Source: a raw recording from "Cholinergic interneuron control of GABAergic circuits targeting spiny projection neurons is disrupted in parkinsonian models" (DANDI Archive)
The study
The authors ask how striatal cholinergic interneurons act on local GABAergic circuits targeting spiny projection neurons, in healthy mice and in Parkinson's disease models. One part images electrically evoked acetylcholine release in brain slices.

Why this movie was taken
It is one of many repeated trials collected to compare control and model mice; it was not chosen for what it shows. It is control mouse 3 (male C57BL/6), slice 1, field 1, trial 1: a live 280 µm sagittal slice under two-photon imaging (920 nm). GRAB-ACh3.0, a membrane sensor, brightens when it binds extracellular acetylcholine. Left: fluorescence, fixed contrast. Right: dF/F against the 3 s before the pulse, from -20% (black) to +150% (white). The field is a disc 50 µm across; displayed pixels are 0.13 µm. Black corners and the central dot are unscanned. The clip runs 0 to 9.042 s in 177 frames, about 0.05 s apart. One electrical pulse is logged at 4.95 s, from a bipolar electrode outside the field. Frames are smoothed over three in time and also in space (more on the right), blurring onset and fine detail; fine flicker is photon noise. Motion and bleaching are uncorrected. No structures are labelled; any drug condition is not given here.

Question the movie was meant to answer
Does sensor fluorescence change around a single electrical pulse, and if so when, where and for how long?

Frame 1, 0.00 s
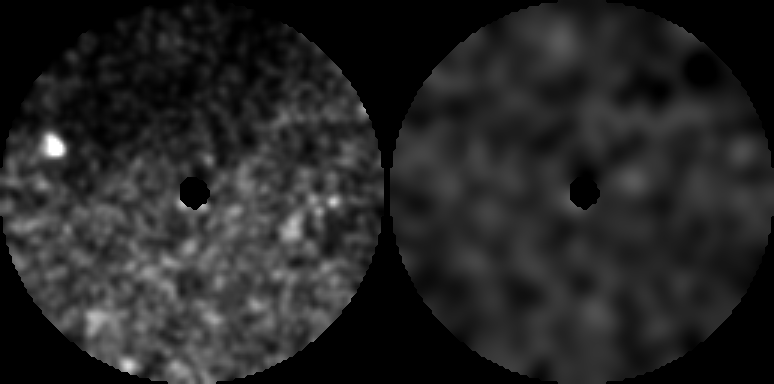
Striatal cholinergic interneurons make up only a few percent of the striatum's neurons, yet their dense, branching axons fill the neuropil with acetylcholine release sites. In slices many of these cells fire spontaneously, so some tonic release is likely, while acetylcholinesterase quickly breaks down what escapes. Released acetylcholine acts on nicotinic receptors on GABAergic interneurons and dopamine axons, and on muscarinic receptors on spiny projection neurons and on the cholinergic terminals themselves, where M2/M4 receptors restrain further release. GRAB-ACh3.0, built on a muscarinic receptor, reports extracellular acetylcholine at the membranes that carry it. The coming pulse should excite cholinergic axons directly, testing how much they release and how fast it is cleared.

For now the tissue is unstimulated. Sensor-bearing membranes form a fine, continuous mesh over most of the field, as expected of neuropil, with individual processes unresolved. One broad sector is much dimmer, so it holds little sensor; it could be a myelinated fibre bundle, a vessel or a cell body. The single compact bright spot is probably autofluorescent lipofuscin or clumped sensor. The dF/F averages about 7% above the pre-pulse baseline, in the sensor-poor sector as well as in the neuropil, which fits sensor not yet bleached better than local release. The mottling on top of it can be photon noise. Tonic acetylcholine could still contribute to this resting signal, because dF/F shows only departures from a reference level.

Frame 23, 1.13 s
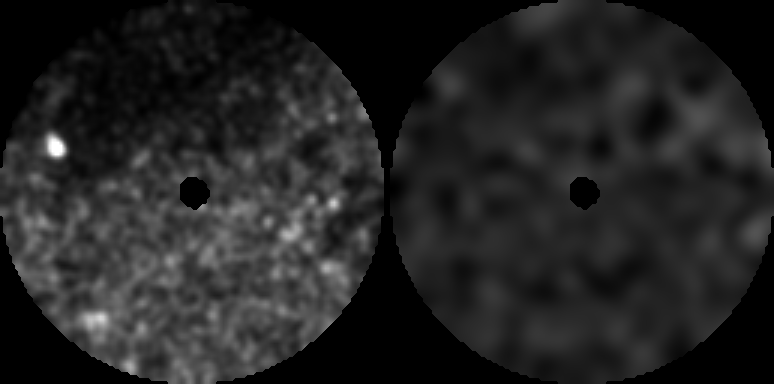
Extracellular acetylcholine gives no sign of a release event during this first second. The dF/F patches change place from frame to frame without growing, spreading or decaying as a release event should. The strongest mottling tends to fall in and beside the sensor-poor sector, where few photons make the ratio unstable, which supports noise over local release.

The sensor-bearing neuropil does dim slightly and steadily, from about 7% to about 4% above the pre-pulse baseline. Such a smooth, field-wide decline is probably bleaching as scanning begins; a slow fall in tonic acetylcholine would look similar.

Cholinergic interneurons may still be firing. Their unsynchronised spikes would probably release small amounts at scattered sites, and acetylcholinesterase could clear these before they sum to a visible signal; this trace cannot tell that from silence. What it does argue against is a large, synchronous spontaneous release across the field.

The dim sector, the compact bright spot and a few brighter points in the neuropil all hold their positions, so they are lasting features of the tissue or its sensor expression, not transmitter signals.

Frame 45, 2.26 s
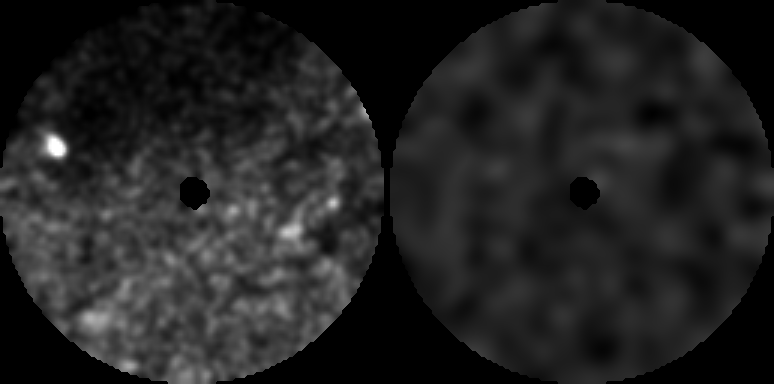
Extracellular acetylcholine shows no detectable release in the neuropil through this second interval. Faint dF/F streaks, such as one at the edge of the sensor-poor sector near 1.9 s, are gone by about 2.05 s. They are isolated, match the surrounding flicker, and lie where few photons make the ratio unstable, so noise explains them better than release.

The slow field-wide dimming continues, from about 4% above the pre-pulse baseline to about its level by 2.05 s. It is smooth and slowing, as bleaching usually is, but a gradual drop in tonic acetylcholine cannot be excluded by dF/F alone. Spontaneous firing of cholinergic interneurons, if present, is probably balanced by acetylcholinesterase, giving a steady level that dF/F cannot show. The sensor-poor sector and bright spots keep their positions, so the slice has not moved noticeably.

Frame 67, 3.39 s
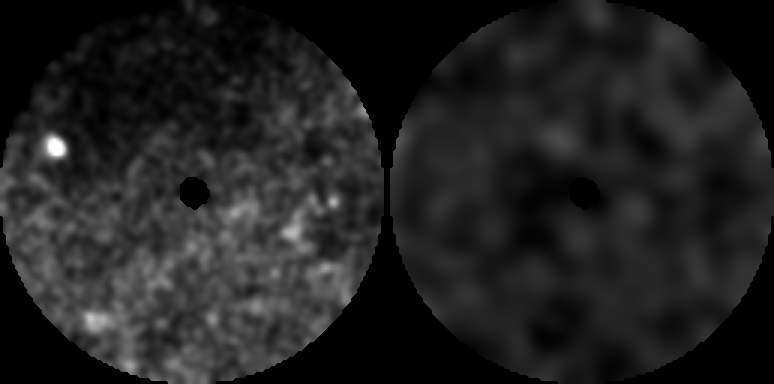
Extracellular acetylcholine remains at its resting level, with no release event visible in the neuropil. Small dF/F patches, such as those near the centre of the field at 3.19 and 3.39 s, do not hold one position or spread, and are no stronger than the surrounding flicker. The sensor-bearing membranes keep their brightness and arrangement.

These frames now fall inside the baseline window, so an average dF/F near zero is partly built in. The useful evidence is the lack of a sustained rise or fall within the interval, which argues against a large synchronous discharge of the local cholinergic axons. Small, scattered releases could still be hidden in the noise.

If the axons have indeed been this quiet, their terminals probably approach the pulse with releasable vesicles well stocked and only modest M2/M4 autoreceptor restraint, though neither can be measured here.

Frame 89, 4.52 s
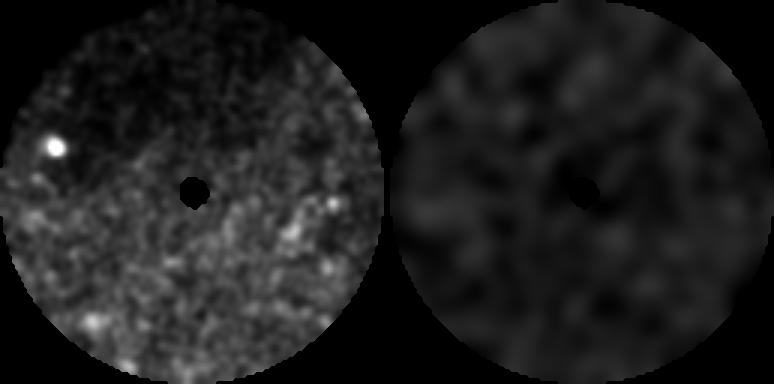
Extracellular acetylcholine stays at its resting level up to about 0.4 s before the pulse, with no release event detectable in the neuropil. The dF/F patches, such as the faint one beside the field's centre at 3.75 s, are gone or elsewhere by the next view and never brighten neighbouring membranes together, as a sizeable release should. The whole field wanders by only 2-3%, ending slightly low, and the sensor-bearing mesh and its brighter points hold steady, so a later abrupt, sustained rise would be hard to put down to drift.

The last note leaned too far toward quiet axons: steady fluorescence fits silence, but equally asynchronous firing whose release is matched by acetylcholinesterase. In slices these interneurons are known to fire on their own at roughly 3-10 Hz (PMC8878708). In that case, terminals would probably meet the pulse partly depressed and under some M2/M4 restraint. The coming response will add to whatever resting tone exists, and dF/F will show only that added part.

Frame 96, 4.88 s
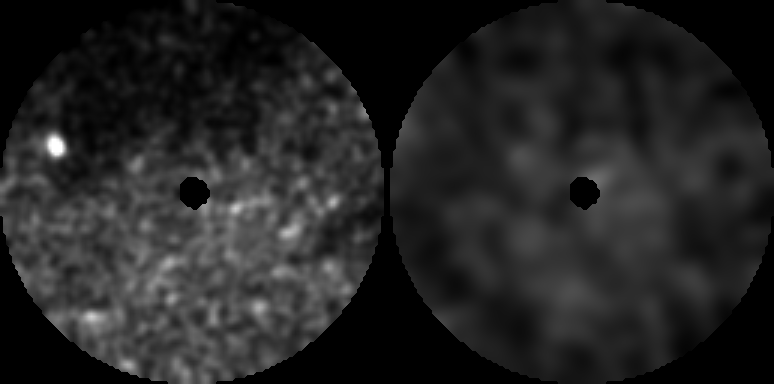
Extracellular acetylcholine stays near its resting level until about 4.83 s, with only the familiar shifting flicker across the neuropil. At 4.88 s the sensor becomes slightly brighter over a broad central area, reaching into the sensor-rich neuropil below it, by nearly 20% close to the centre and about 8% on average. The field average normally changes by only about 1% between frames, so this rise is unlikely to be chance and is probably the first sign of evoked release.

It should not be read as release before the 4.95 s pulse: the three-frame averaging mixes in the next frame, whose acquisition probably overlaps the pulse. Evoked release should keep growing after 4.95 s.

If it is release, the breadth would fit many cholinergic terminals being excited almost together, with their acetylcholine briefly outpacing acetylcholinesterase, instead of one active site. The compact bright spot moves by only about 0.1 µm, far too little to brighten such a broad area, so slice movement is an unlikely cause.

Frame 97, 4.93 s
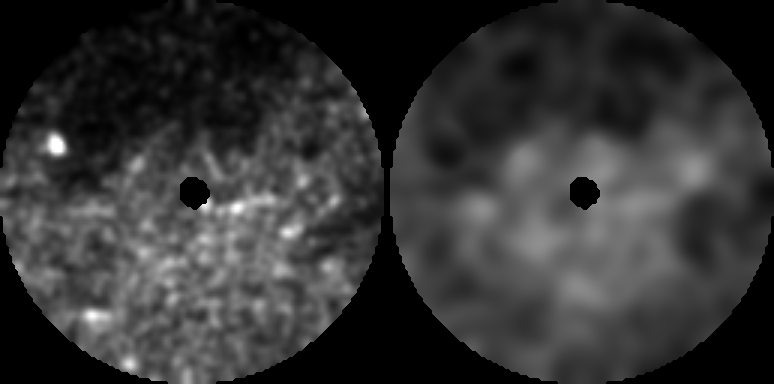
The cholinergic axons have now very probably released acetylcholine in response to the pulse. GRAB-ACh3.0 brightens clearly across the central and lower neuropil, by roughly 40-60% in many places and well above the earlier flicker. The growth from 4.88 s supports reading that faint rise as the averaged-in start of this response. The frame is labelled just before 4.95 s, but its averaging includes the next one, so exact latency is not measurable.

The pulse probably fires many axons directly; calcium entry then triggers vesicle fusion, and acetylcholine spreads faster than acetylcholinesterase removes it. Such a broad rise fits many overlapping release sites, and the brighter patches within it could be denser release or noise. A thin process beside the centre, faint at rest, also stands out more, perhaps a sensor-bearing neurite.

The tissue itself shifts with the pulse: the compact bright spot, which does not respond to acetylcholine, moves by about 0.2 µm. A shift this small cannot brighten the whole neuropil, but it could alter fine local detail.

The sensor-poor sector barely responds, as expected where little sensor can report. The weaker outer neuropil may have been scanned at a different moment, so an outward-travelling wave cannot be inferred.

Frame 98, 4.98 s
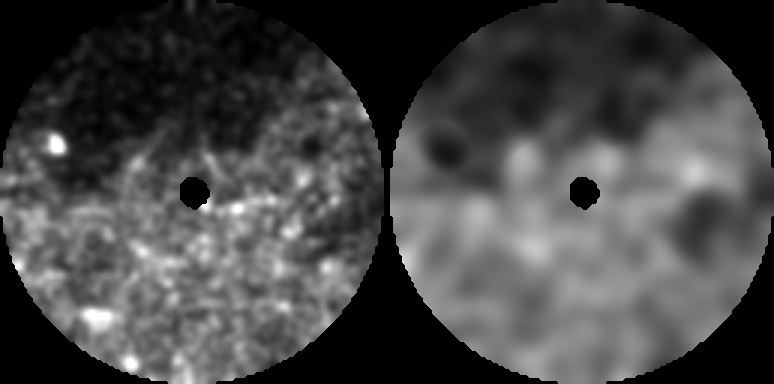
Acetylcholine is now raised throughout the sensor-rich neuropil, as release from many cholinergic terminals still outpaces acetylcholinesterase. GRAB-ACh3.0 climbs to about 50-85% above baseline in most places, averaging two-thirds, with patches near 110%, and the rise persists as evoked release should. The outer neuropil, weaker at 4.93 s, has nearly caught up with the centre, which fits near-synchronous release across the field better than a single source. Part of this climb may be sensor binding and frame averaging, so the release itself could already be over.

The compact bright spot stays bright in raw fluorescence but shows almost no dF/F, which favours autofluorescent lipofuscin over functional sensor, though clumped, unresponsive sensor remains possible. A rounded area to the side of the centre also responds weakly, perhaps a cell body or another sensor-poor structure. The dim sector responds weakly too, but with so little sensor there, this does not show that acetylcholine is absent.

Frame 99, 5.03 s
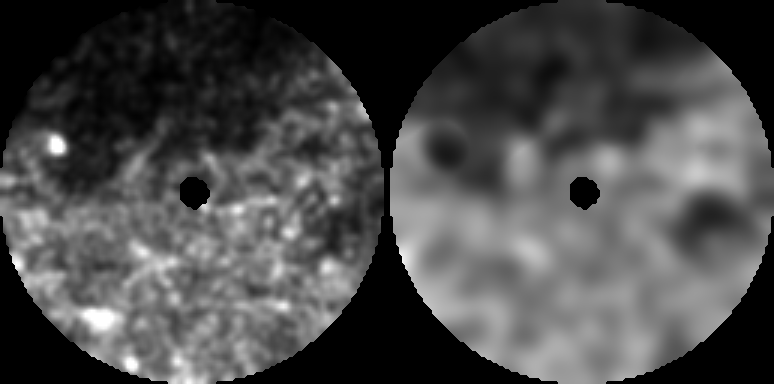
The acetylcholine signal is levelling off, with GRAB-ACh3.0 holding at about 55-85% above baseline across the sensor-rich neuropil, a mean of about 70%. Around the centre it has already begun to fall, from roughly 75% to 65%, while neuropil near the field's edge still gains, from roughly 60% to above 70%. The centre was also first to rise, so the edge is probably just sampled at a different moment in each scan, and the fast rise is nearly over everywhere. Release after a single pulse is usually brief; this near-plateau probably reflects sensor still binding, or holding, acetylcholine while acetylcholinesterase and diffusion already remove it. Continued release cannot be excluded.

Stronger patches, including one below and beside the centre at about 110%, keep their places. That could mean denser release sites or more responsive membrane, but successive frames share averaged data, so their persistence is only weak evidence.

The weakly responding rounded area to the side covers a dim patch in raw fluorescence and a cluster of bright points bordering it. A cell body that excludes sensor, with autofluorescent granules around it, would explain both better than a local lack of release. The large dim sector also remains weak.

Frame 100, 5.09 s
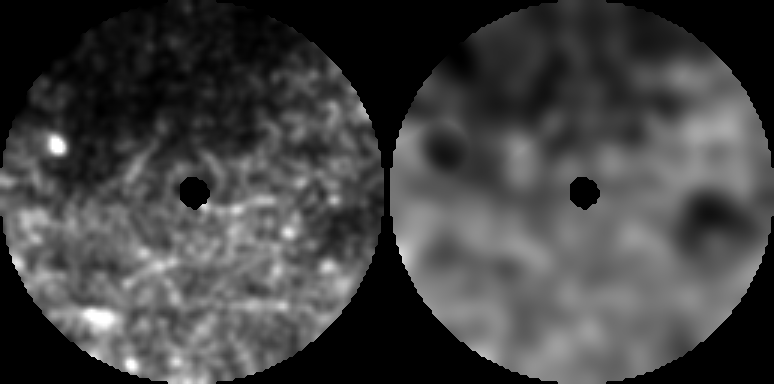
The acetylcholine signal has passed its peak and begun to fall, so removal by acetylcholinesterase and diffusion is probably now outpacing any remaining release. GRAB-ACh3.0 drops from a mean of about 70% to about 57% above baseline, with most neuropil at 50-65%. The drop occurs nearly everywhere in the sensor-rich neuropil, so noise in individual patches is an unlikely cause. A simultaneous decline also fits local breakdown better than acetylcholine draining toward one side.

The early fall means the sensor lets go of acetylcholine quickly enough to show clearance soon after release. The small tissue shift that came with the pulse is still fully present, so the fall is not the slice sliding back into place.

The stronger patch below and beside the centre weakens but keeps its place, and the rounded, weakly responding area stays dark, consistent with fixed differences in tissue or sensor content.

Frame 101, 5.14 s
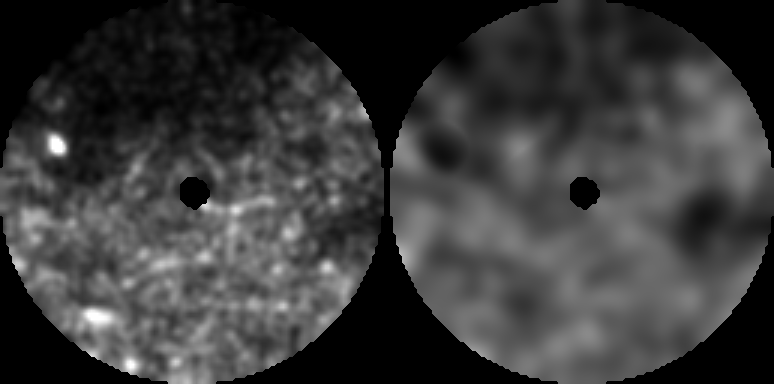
Acetylcholine clearance continues, with acetylcholinesterase and diffusion probably now removing transmitter faster than the terminals add any. GRAB-ACh3.0 falls again across the sensor-rich neuropil, from roughly 50-65% to about 35-50% above baseline, a smaller step than the one before. A decline that continues while slowing fits transmitter loss and sensor unbinding better than a brief focus shift, and the fine processes beside the centre stay in place, although shared frame averaging smooths the curve.

The signal has lost more than a third of its peak in about 0.1 s, so clearance and sensor unbinding together are fast.

Neuropil on opposite sides of the centre dims together, with no moving front, consistent with acetylcholine being broken down locally throughout the tissue. The rounded area to the side still barely responds.

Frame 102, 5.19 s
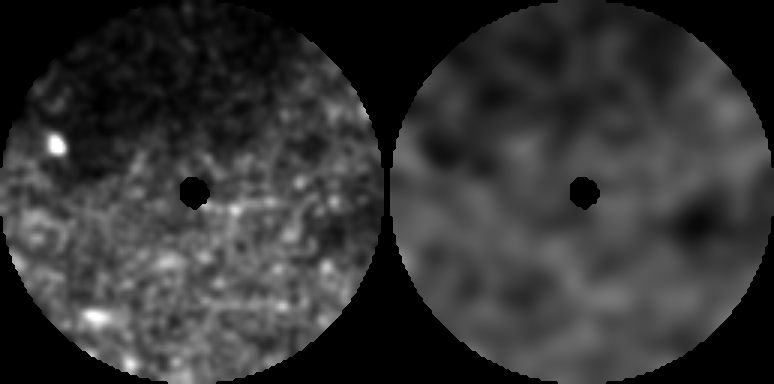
Acetylcholine clearance continues, and nothing suggests a second wave of release. GRAB-ACh3.0 falls again across the sensor-rich neuropil, from roughly 40-50% to about 30-40% above baseline, so under half the peak response remains about 0.24 s after the pulse. The last few steps each remove a similar fraction, roughly a fifth to a quarter, as expected if release has largely stopped and acetylcholinesterase, diffusion and sensor unbinding set the decay. The sensor may still outlast the free transmitter, so this curve gives only an upper limit on how long acetylcholine itself stays raised.

Activated M2/M4 autoreceptors could be helping to keep the terminals quiet, but a single pulse cannot show this.

The rounded area to the side stays near baseline. A smaller weak patch below the centre persists within sensor-rich neuropil, but shared frame averaging and the shrinking signal make it hard to separate from noise. The remaining response is still widespread, which argues against a few sites releasing for longer.

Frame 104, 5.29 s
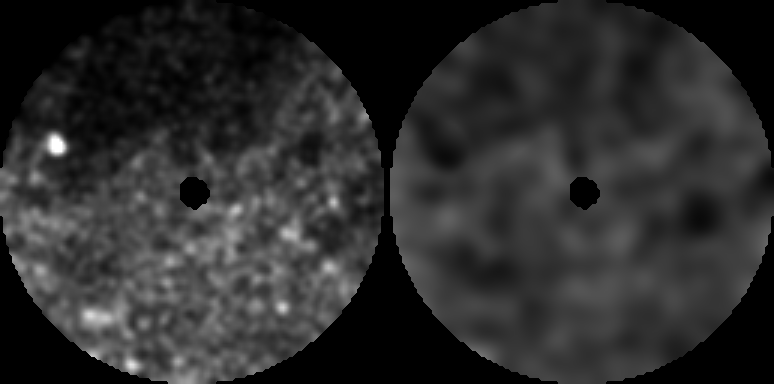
Acetylcholine clearance is now well advanced, with no sign of renewed release. GRAB-ACh3.0 falls from roughly 30-40% to about 15-25% above baseline across the sensor-rich neuropil, leaving about a quarter of the peak 0.34 s after the pulse. The steps keep shrinking roughly in proportion to what remains, which fits acetylcholinesterase, diffusion and sensor unbinding acting on a single brief release. Free acetylcholine may already be close to its resting level, with the sensor still catching up.

The thin process beside the centre becomes less distinct as the response fades. The tissue shift that began with the pulse has hardly relaxed, so the fading follows acetylcholine more than position, which supports a sensor-bearing neurite.

The stronger patch below and beside the centre is losing its outline, and the small weak patch I described below the centre has shifted, so both are now poor evidence for fixed release or sensor differences. The rounded area to the side remains near baseline, although some of its bright points are dimmer than before the pulse, so the tissue shift also shapes how it looks.

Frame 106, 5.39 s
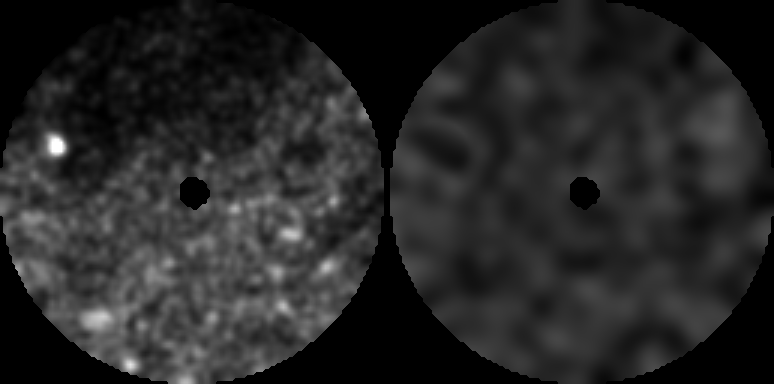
Acetylcholine clearance is nearing completion, with no renewed release. GRAB-ACh3.0 falls from roughly 15-25% to about 5-15% above baseline across most of the sensor-rich neuropil, leaving about a seventh of the peak 0.44 s after the pulse. The signal again roughly halves in 0.1 s, which still fits acetylcholinesterase, diffusion and sensor unbinding after one brief release.

The thin process beside the centre is fainter but still traceable, only a little more distinct than at rest. The rounded area to the side is harder to pick out because the neuropil around it has fallen to within about 10% of its level, as expected if this area never responded much.

Neuropil near the edge on that same side stays brighter, at about 20-25%. Slower local clearance is possible, but flicker now rivals the residual signal. The compact bright spot sits slightly below baseline beside a brighter rim because the tissue still lies about 0.2 µm from its pre-pulse position, so such local residues deserve caution.

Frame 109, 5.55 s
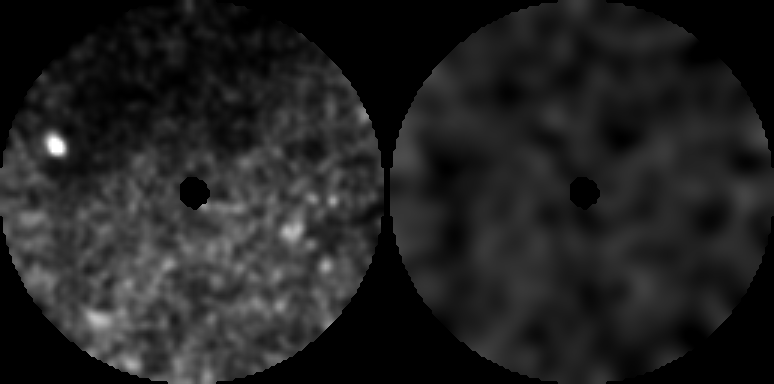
Evoked acetylcholine has almost returned to its resting level, and no renewed release is visible. GRAB-ACh3.0 settles from about 5-15% to roughly 0-10% above baseline across the sensor-rich neuropil by 5.55 s, 0.6 s after the pulse. What remains is about the size of the flicker, so an exact end point cannot be read, and a small tail of transmitter or of still-bound sensor could persist.

The brighter neuropil near the edge, which I considered a possible site of slower clearance, has faded into its surroundings by 5.50 s, so it now looks more like noise or a brief lag than a lasting local difference. Acetylcholinesterase and diffusion therefore seem to have cleared the pulse at a similar pace across the field.

A few bright points in the neuropil are dimmer or blurred while the surrounding mesh holds its brightness. The tissue is still displaced by roughly 0.15-0.2 µm, and a matching change in focus is likely, so local differences are less reliable than the field-wide decline. That the acetylcholine signal has gone while the shift remains confirms that the shift did not produce it.

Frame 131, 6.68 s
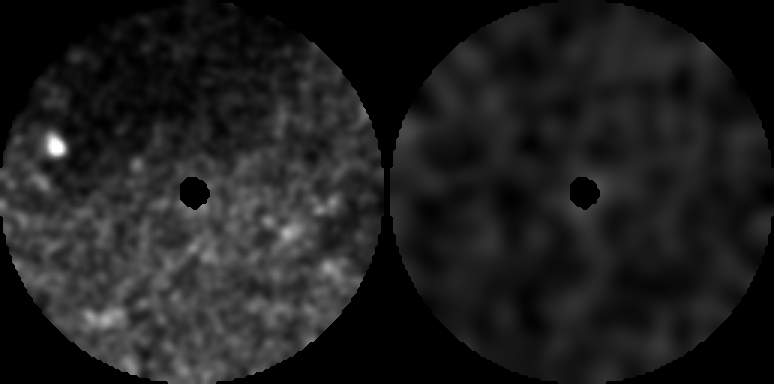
Extracellular acetylcholine is back at its resting level within the flicker, and stays there to 6.68 s, about 1.7 s after the pulse. GRAB-ACh3.0 varies around baseline throughout the neuropil, and small patches, such as those around the centre at 5.75 and 5.91 s, change shape or vanish by the next view. One pulse therefore evoked a single, brief, field-wide rise, with no visible second wave of release.

The neuropil as a whole drifts from about baseline at 5.7-6.2 s to about 3% below it at 6.68 s. Cholinergic interneurons often pause after synchronous excitation, for about 0.6 s in slices even after one evoked spike (PMC12187130), and M2/M4 autoreceptors could lower tonic release. A pause should give an early dip that recovers, whereas this decline is slow and continues the dimming seen before the pulse, so bleaching explains it better.

The tissue slides back toward its pre-pulse position over about a second: the compact bright spot has regained most of its 0.2 µm displacement by 6.3 s. Movement evoked by the pulse therefore outlasts the acetylcholine signal, and the slightly negative dF/F area at the spot more likely reflects movement or bleaching than transmitter.

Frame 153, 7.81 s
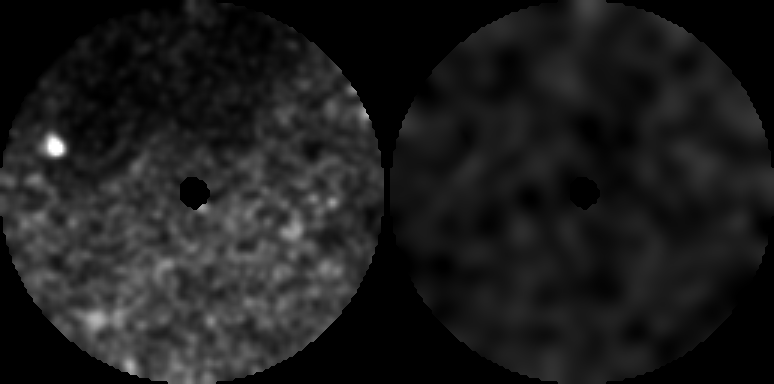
Extracellular acetylcholine stays at its resting level to 7.81 s, almost 2.9 s after the pulse, with no delayed release or rebound visible. GRAB-ACh3.0 only flickers around a slowly falling level. A slightly low patch beside the centre, near the edge of the sensor-poor sector, appears at 7.45 and 7.60 s but has changed shape by 7.81 s, and it is no stronger than the other mottling.

The neuropil as a whole now sits about 4-5% below baseline, a little lower than at 6.68 s. Interneuron pauses usually last a few hundred milliseconds, so a decline still deepening this late is more likely slow bleaching. M2/M4 restraint of tonic release could also have outlasted the transmitter, though this trace cannot show it.

The mesh and the compact bright spot are back in their pre-pulse places, so the sensor-bearing tissue shows no lasting displacement. The terminals are probably refilling their vesicle pools, but only a second pulse could test that.

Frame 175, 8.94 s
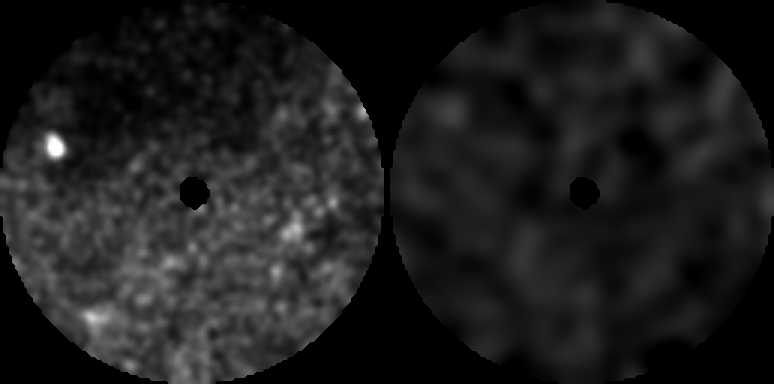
Extracellular acetylcholine stays at its resting level to 8.94 s, about 4 s after the pulse, with no late release. GRAB-ACh3.0 flickers around a level about 4-5% below baseline; even the clearest streak, beside the centre at 8.37 s, is gone by 8.58 s. The sensor-bearing mesh keeps its arrangement. Across the whole recording the resting signal has fallen by about 10%, fastest at the start and nearly flat by now, which fits progressive bleaching better than an interneuron pause.

Overall, one pulse evoked a single field-wide acetylcholine rise that peaked within about 0.1 s, roughly halved over the next 0.1-0.15 s and was lost in the flicker by about 0.6 s. That fits brief, near-synchronous release followed by clearance. Acetylcholinesterase probably matters: in striatal slices a drug that inhibits it prolongs the GRAB-ACh3.0 signal after a pulse (PMC13449880). Diffusion may dominate close to the release sites (PMC8878708), and no inhibitor tested either here. I stressed direct axon excitation, but the electrode could also have recruited cholinergic interneurons through glutamatergic axons, and this trial cannot separate the two.

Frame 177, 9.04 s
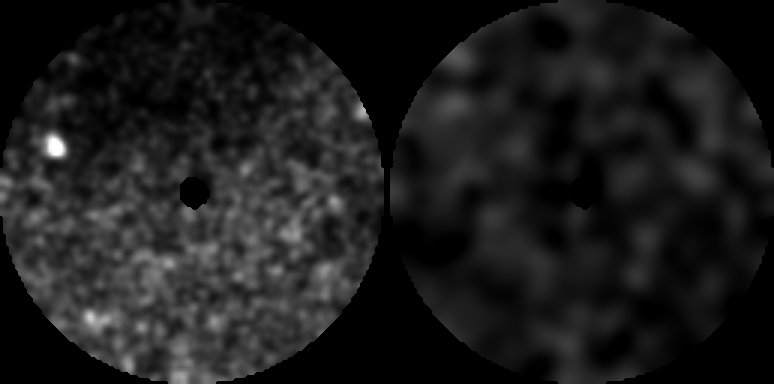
Extracellular acetylcholine remains at its resting level as the recording ends, about 4.1 s after the pulse, with no late release visible. GRAB-ACh3.0 averages about 6% below baseline across the neuropil, in line with the slow bleaching. The mottling is a little stronger at 9.04 s, but bright and dark patches are mixed, and a release event should brighten neighbouring membranes together. The last frame has no later frame to average with, which probably explains the extra noise.

The sensor-bearing mesh, the dim sector and the compact bright spot keep their places, so the tissue shows no visible lasting change from the pulse. Acetylcholinesterase and the return of any tonic firing have probably restored the usual balance of release and breakdown, though the resting level itself is not measured. Whether the terminals have regained full release capacity, or are still under M2/M4 restraint, would need a second pulse to test.

